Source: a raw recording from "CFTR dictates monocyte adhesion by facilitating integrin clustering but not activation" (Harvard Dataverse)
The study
The authors study how the chloride channel CFTR, mutated in cystic fibrosis, affects monocyte adhesion and the integrins involved. Flow-chamber recordings were made on three days, with or without the chemokine CCL2 and with 0, 10 or 50 µM CFTR inhibitor.

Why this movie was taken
It is one of many fields recorded to compare monocyte behaviour under flow between conditions; it was not chosen for what it shows. Here there is no CCL2 (inferred from the folder label) and 50 µM inhibitor (compound and timing not recorded). The paper describes a chamber coated with P-selectin and ICAM-1. The monocytes' source is not recorded for this assay. Single panel, transmitted light with DIC-like relief; nothing is fluorescently labelled, so integrins cannot be seen. Dark bands at top and bottom appear to be channel walls. Flow is inferred to run right to left; shear stress and time since flow began are unknown. 30 raw frames, 0.1 s apart (inferred), 0 to 2.9 s; about 0.97 µm per pixel (inferred). Contrast is fixed, with no registration or shading correction. 'Adherence' names the assay, not each cell's behaviour. Cell density differs between fields.

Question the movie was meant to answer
How do monocytes behave on this surface under flow with the CFTR inhibitor and without CCL2, and do individual cells differ?

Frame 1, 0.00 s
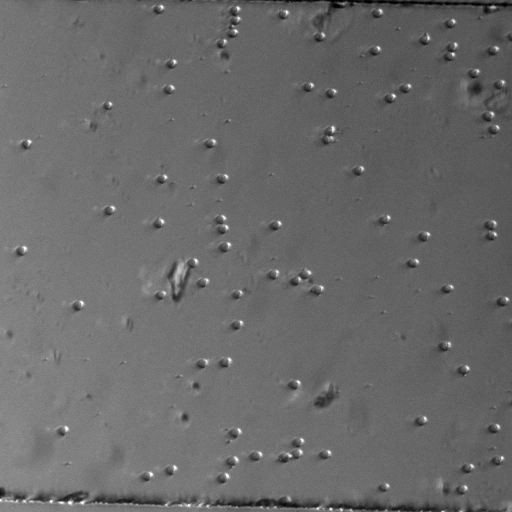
Monocytes leave the bloodstream by first catching on the vessel wall, and this chamber rebuilds that step with two wall molecules under flow. In other work, PSGL-1 on monocyte microvilli forms fast, short-lived bonds with P-selectin, so a cell rolls as bonds break at its rear and form at its front. β2 integrins such as LFA-1 and Mac-1 bind ICAM-1 firmly only once activated. CCL2, acting through CCR2, normally supplies that signal, driving talin and kindlin to the integrin tails so that a rolling cell slows and arrests. Without CCL2 here, P-selectin should carry much of the load, although PSGL-1 engagement can itself partly activate integrins. The 50 µM inhibitor asks whether CFTR chloride transport influences this balance.

Several dozen monocytes lie in the focal plane, near or on the coated wall, as sharp, rounded bodies. None has clearly flattened or polarised, so none shows the spreading that can follow firm arrest. Most are single; some sit in pairs or short chains, perhaps because captured cells help recruit others, or by chance. A still image cannot separate rolling, arrested and loosely settled cells; displacement along the flow, cell by cell, will do that.

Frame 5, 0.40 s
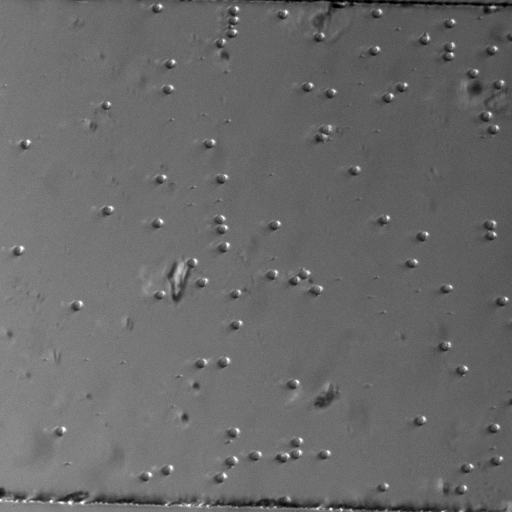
Most of these monocytes are creeping along the wall, neither firmly arrested nor carried freely in the stream. Over 0.4 s the typical cell advances downstream by about 1 µm, a tenth of its diameter, and faster ones by a quarter or more, while marks on the surface stay put, so this is cell movement. At the inferred scale that is roughly 1 to 6 µm/s, which suits slow P-selectin rolling, with PSGL-1 bonds breaking at the rear as others form ahead; rotation itself is not resolved here.

Speeds differ between neighbours. One cell does not move at all and a few advance less than 0.4 µm, through stronger integrin-ICAM-1 holding or a brief pause between bond breakages; 0.4 s cannot separate these. In one stacked pair, both monocytes surge after about 0.1 s: the leading one covers about 6 µm, two-thirds of a diameter, and its partner about 3 µm. They probably lost load-bearing bonds close together in time, and one may have tugged the other through their contact; material stuck to them could contribute. CFTR's role needs comparison with untreated fields.

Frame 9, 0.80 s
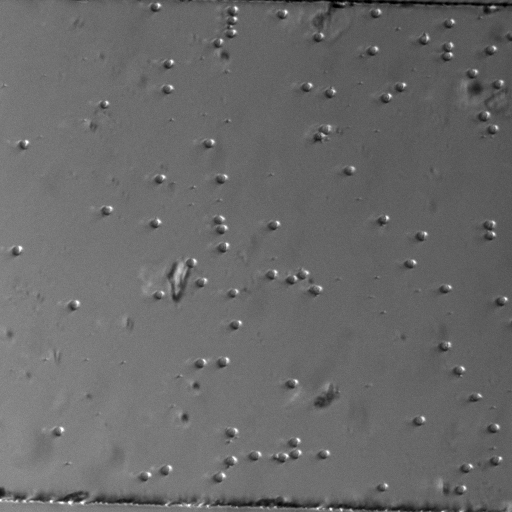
A monocyte already at the wall appears to lose its hold and be caught again further downstream. At the inlet edge of the field a cell creeps by only a micrometre or two up to 0.40 s; 0.1 s later the edge is empty and a monocyte on the same flow line sits about 37 µm, nearly four diameters, downstream, where it advances less than 1 µm in the next 0.3 s. If these are the same cell, as position and timing suggest, it averaged at least 370 µm/s while loose and then about 3 µm/s. Complete bond loss, a short ride in the near-wall stream and recapture by PSGL-1 on P-selectin, whose bonds form rapidly without chemokine, explain this best; a fresh cell arriving as the edge cell left, or a brief ICAM-1 bond, cannot be excluded. At least this cell can therefore be caught in the inhibitor condition.

Established cells mostly creep on at about 1–5 µm/s. One isolated monocyte advances half a diameter, about 13 µm/s, probably with fewer or shorter-lived bonds, while a few others move 0.3 µm or less. Those few may be integrin-held or pausing; 0.4 s is too short to call arrest.

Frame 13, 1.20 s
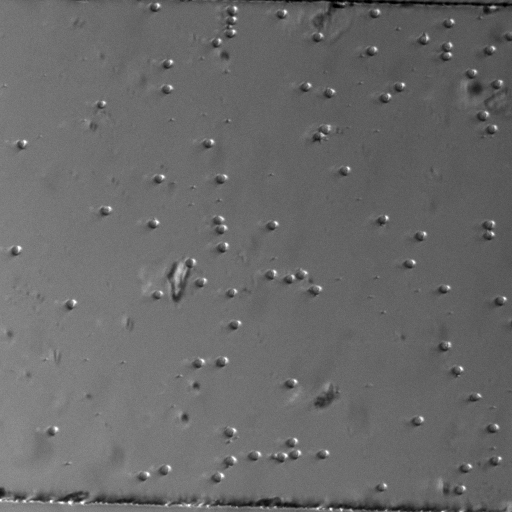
Rolling persists, and the differences between monocytes are now clearer than any general change in speed. Most still creep downstream at about 1–4 µm/s, as expected when several bonds share the drag and only a few break at a time. A handful of isolated cells, mostly toward the outlet, cover roughly 7–14 µm/s. The fastest, near the lower wall, moves half a diameter and speeds up to about 22 µm/s in the last 0.1 s, probably as load-bearing bonds fail faster than new ones form.

Near-neighbours also part: in the lower cluster, a monocyte advances about 2.5 µm while the cell beside it advances about 0.5 µm. Local flow should be similar for both, so ligand density, PSGL-1 number or partial integrin activation may differ. A few cells, including a pear-shaped one, shift by 0.3 µm or less, but may simply be pausing. No monocyte visibly detaches into the stream or spreads.

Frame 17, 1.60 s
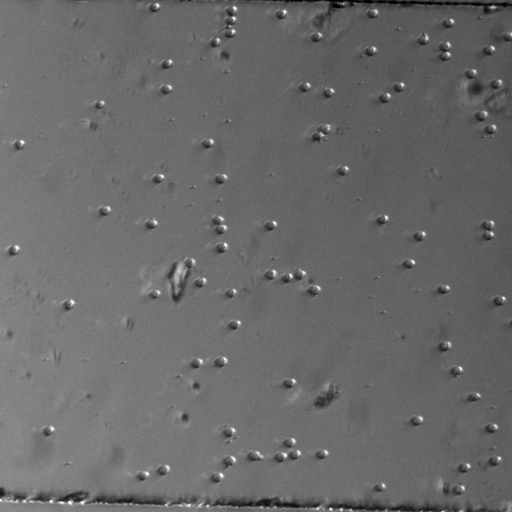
Rolling is uneven, and the runaway suggested by the fastest monocyte did not happen. That cell, near the lower wall toward the outlet, covers about 1.5 µm in the first 0.1 s, slows to about 0.7 µm per 0.1 s and then picks up again, for about 4 µm overall (roughly 10 µm/s). Surge and slowdown are what one expects if load-bearing bonds fail and the cell rotates or slips until new PSGL-1–P-selectin bonds take the drag; a brief integrin–ICAM-1 bond could also slow it. So its earlier acceleration does not mean it was coming loose.

Most monocytes still advance about 1–5 µm/s. In the central row of three, the leading cell moves only about 0.4 µm while the two behind it advance 1.4–2 µm and close in. Such differences under similar flow point to cell-specific or local bonding. In the lower cluster, a small particle leaves the front of one monocyte and within about 0.2 s lodges against the rear of the next, some 11 µm downstream; it may be a platelet or vesicle. A few monocytes, including the pear-shaped one, shift by 0.4 µm or less, which favours stronger holding over a brief pause but does not prove integrin arrest. I see no clear new capture, detachment or spreading.

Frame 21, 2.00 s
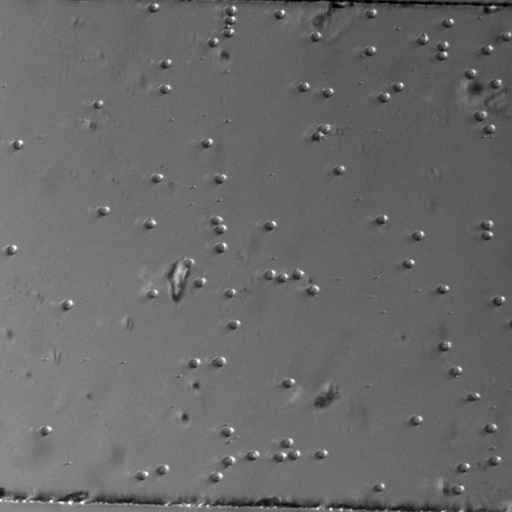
Rolling is now resolved as a single slip-and-catch. In the central row of three monocytes, the middle cell creeps about 1 µm in 0.2 s, advances about 3 µm within the next 0.1 s (roughly 30 µm/s), then slows to about 0.5 µm per 0.1 s, leaving its follower and closing on the slow leader. It probably lost some load-bearing PSGL-1–P-selectin bonds and was caught by others within 0.1 s. Its jump is less than a tenth of the speed of the cell that swept in from the inlet edge, at least 370 µm/s, so it was probably never fully released.

Other fast cells, such as the top one in the lower cluster, cover a similar 2.5 µm in smaller steps, as expected if bonds fail one at a time. Nearby, the small particle lodged behind a monocyte is carried over the cell's face, so its upstream projection disappears; the monocyte itself has probably not retracted anything. Most still creep at 1–5 µm/s, while the pear-shaped cell and a touching pair beside surface debris advance less than 0.5 µm; integrin holding or snagging could explain this. No monocyte visibly arrives from the stream, detaches or spreads.

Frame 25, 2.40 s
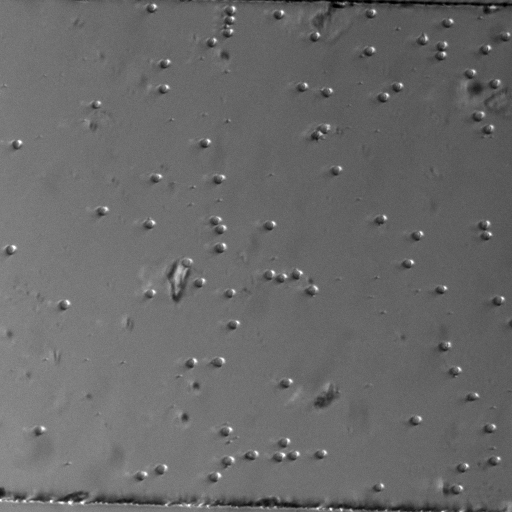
A fast-rolling monocyte has slipped again, so this cell seems repeatedly short of load-bearing bonds. Near the lower wall toward the outlet, the fast cell followed earlier advances only about 1–1.5 µm per 0.1 s, then jumps about 3 µm in the last 0.1 s (roughly 30 µm/s). Drag probably broke its rear PSGL-1–P-selectin bonds before enough new ones formed. Whether it is caught again or comes loose cannot yet be judged.

The middle monocyte of the central row, which slipped earlier, now advances only about 1 µm in 0.4 s, supporting its recapture by new bonds; integrin–ICAM-1 contacts may be helping.

Elsewhere, most cells roll at about 1–5 µm/s. Two side-by-side monocytes drift apart as the leader covers about 3 µm and its follower about 1 µm, again suggesting cell-specific or local bonding. The pear-shaped cell and the pair by debris still advance less than 1 µm. No monocyte visibly arrives from the stream, detaches or spreads.

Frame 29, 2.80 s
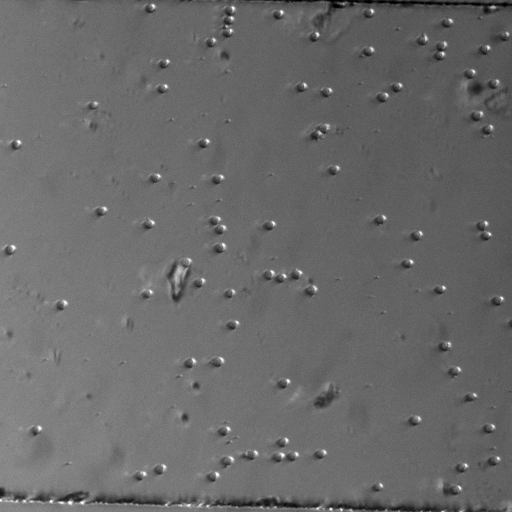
The fast monocyte near the lower wall toward the outlet has been caught again rather than torn loose. After its 3 µm jump it advances about 1.3 µm and then only 0.6–0.7 µm per 0.1 s, roughly 3 µm in all, so new bonds, most simply PSGL-1–P-selectin, probably took the drag within 0.1–0.2 s. As with the middle cell of the central row, which now moves only about 0.6 µm in 0.4 s, losing bonds leads to a slip, not release.

Touching or adjacent monocytes again differ. In two pairs toward the inlet, one cell advances about 1–2 µm while its partner shifts by 0.5 µm. Similar flow points to cell-specific bonding, perhaps partial integrin activation.

The pear-shaped cell and a stack of three near the upper wall advance less than 1 µm, while most monocytes roll at about 1–5 µm/s. With the inhibitor present, rolling and near-stationary cells coexist; whether CFTR sets that balance needs untreated fields. No monocyte visibly arrives from the stream, detaches or spreads.

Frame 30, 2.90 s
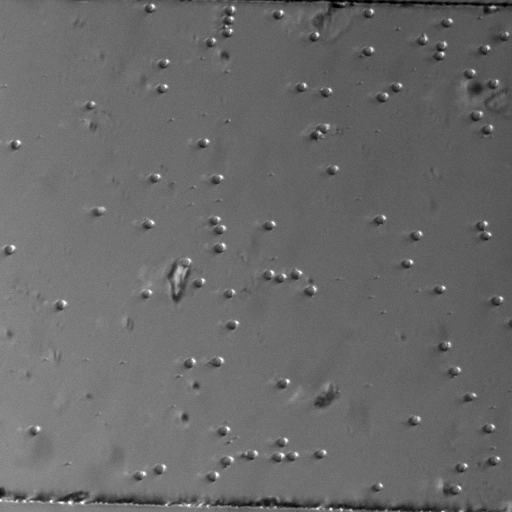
Two more monocytes are slipping as the recording ends. One isolated cell, in the middle of the channel toward the outlet, advances about 2.5 µm in 0.1 s (roughly 25 µm/s) after long creeping at 2–4 µm/s, and looks blurred while its neighbours stay sharp, so it was probably moving quickly during the exposure. Some of its load-bearing PSGL-1–P-selectin bonds have probably just failed. Slight lifting out of focus is also possible, and its recapture or release falls outside the movie.

Another cell nearer the upper wall moves just as far, about 2.6 µm, after 2 µm in the 0.1 s before, so its hold is also failing. The earlier fast cell near the lower wall creeps about 1.4 µm, still held after its jump. Most others shift by 0.3 µm or less, too little in one interval to separate slow rolling from a pause.

Over 2.9 s without added CCL2 and with inhibitor, slow rolling, slip-and-catch and near-stationary holding coexist, with no visible spreading. This suggests limited integrin-driven arrest, but not whether CFTR is responsible.

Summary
Monocytes were held at the wall by short-lived bonds, probably PSGL-1 on P-selectin, strong enough to resist the flow but too brief to stop most cells. From 0 to 2.9 s most monocytes advanced about 4–12 µm (median 6.7), averaging 1.5–4 µm/s. The fastest, near the lower wall toward the outlet, covered about 28 µm (10 µm/s). Most movement was steady creeping, broken in some cells by slips. Between 0.4 and 0.5 s a cell creeping at the inlet edge apparently came loose, travelled about 37 µm and was caught, then crept at about 2–3 µm/s. At about 1.9 s a central cell slipped about 3 µm in 0.1 s and was caught. At about 2.4 s the fast cell jumped about 3 µm and was also caught. Bond loss followed by rapid rebinding explains this best, though neither bonds nor cell rotation were seen.

Over the whole movie the pear-shaped cell moved about 2.4 µm and the upper stack 5–7 µm, so they were slow rollers, not arrested. I saw no spreading, and no release without recapture.

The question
Partly answered. Without CCL2 and with inhibitor, nearly all monocytes rolled slowly. Individuals clearly differed: one cell below mid-channel toward the inlet did not move, most crept, and a few covered 15–28 µm. Slips near 1.9 and 2.4 s ended in recapture. Scarce stationary cells and no spreading fit limited integrin activation, but integrins are invisible.

Other fields of the same day, measured alike, put this in context. Two fields without CCL2 or inhibitor rolled almost identically (median 5.7 and 6.1 µm in 2.9 s, about 1% stationary), as did two more inhibitor fields (6.2 and 6.4 µm). With CCL2 and no inhibitor, 80 of 92 cells in one field moved less than 1 µm. Missing chemokine therefore explains the lack of arrest, and no inhibitor effect on rolling is apparent. Density differs, shear is unknown and fields are few; an effect of CFTR on CCL2-driven arrest cannot be judged here.

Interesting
The apparent release and recapture at the inlet edge suggests that losing the wall need not end a monocyte's encounter with it: the cell was held again within four diameters. Confidence is moderate, because a second cell could have replaced the first. Faster imaging with the edge cell in view, and PSGL-1 or β2-blocking antibody, would test which bonds catch it.

One cell stayed still throughout, with unchanged internal texture, among rolling neighbours. It could have high-affinity integrin without added chemokine, since P-selectin alone can locally activate β2 integrins in neutrophils (PMC9692129), or be snagged or damaged. Confidence is high for stillness, low for cause. Longer recording, β2-blocking antibody, activation-reporter antibody and a viability dye would test this.

A small particle travels through the lower cluster at about 15 µm/s on average: it passes over one monocyte, pauses at its front, hops to the next at 1.2–1.4 s and passes over that too. It moves faster than either cell, so it is not simply a mark on a rolling surface. Confidence is high for the path, low for identity; it may be a platelet or vesicle. CD41 and membrane labelling with faster imaging would tell.

The six monocytes nearest the outlet rolled about twice as far as the rest, but none of the four other fields without CCL2 shows this, so it is probably chance or local.

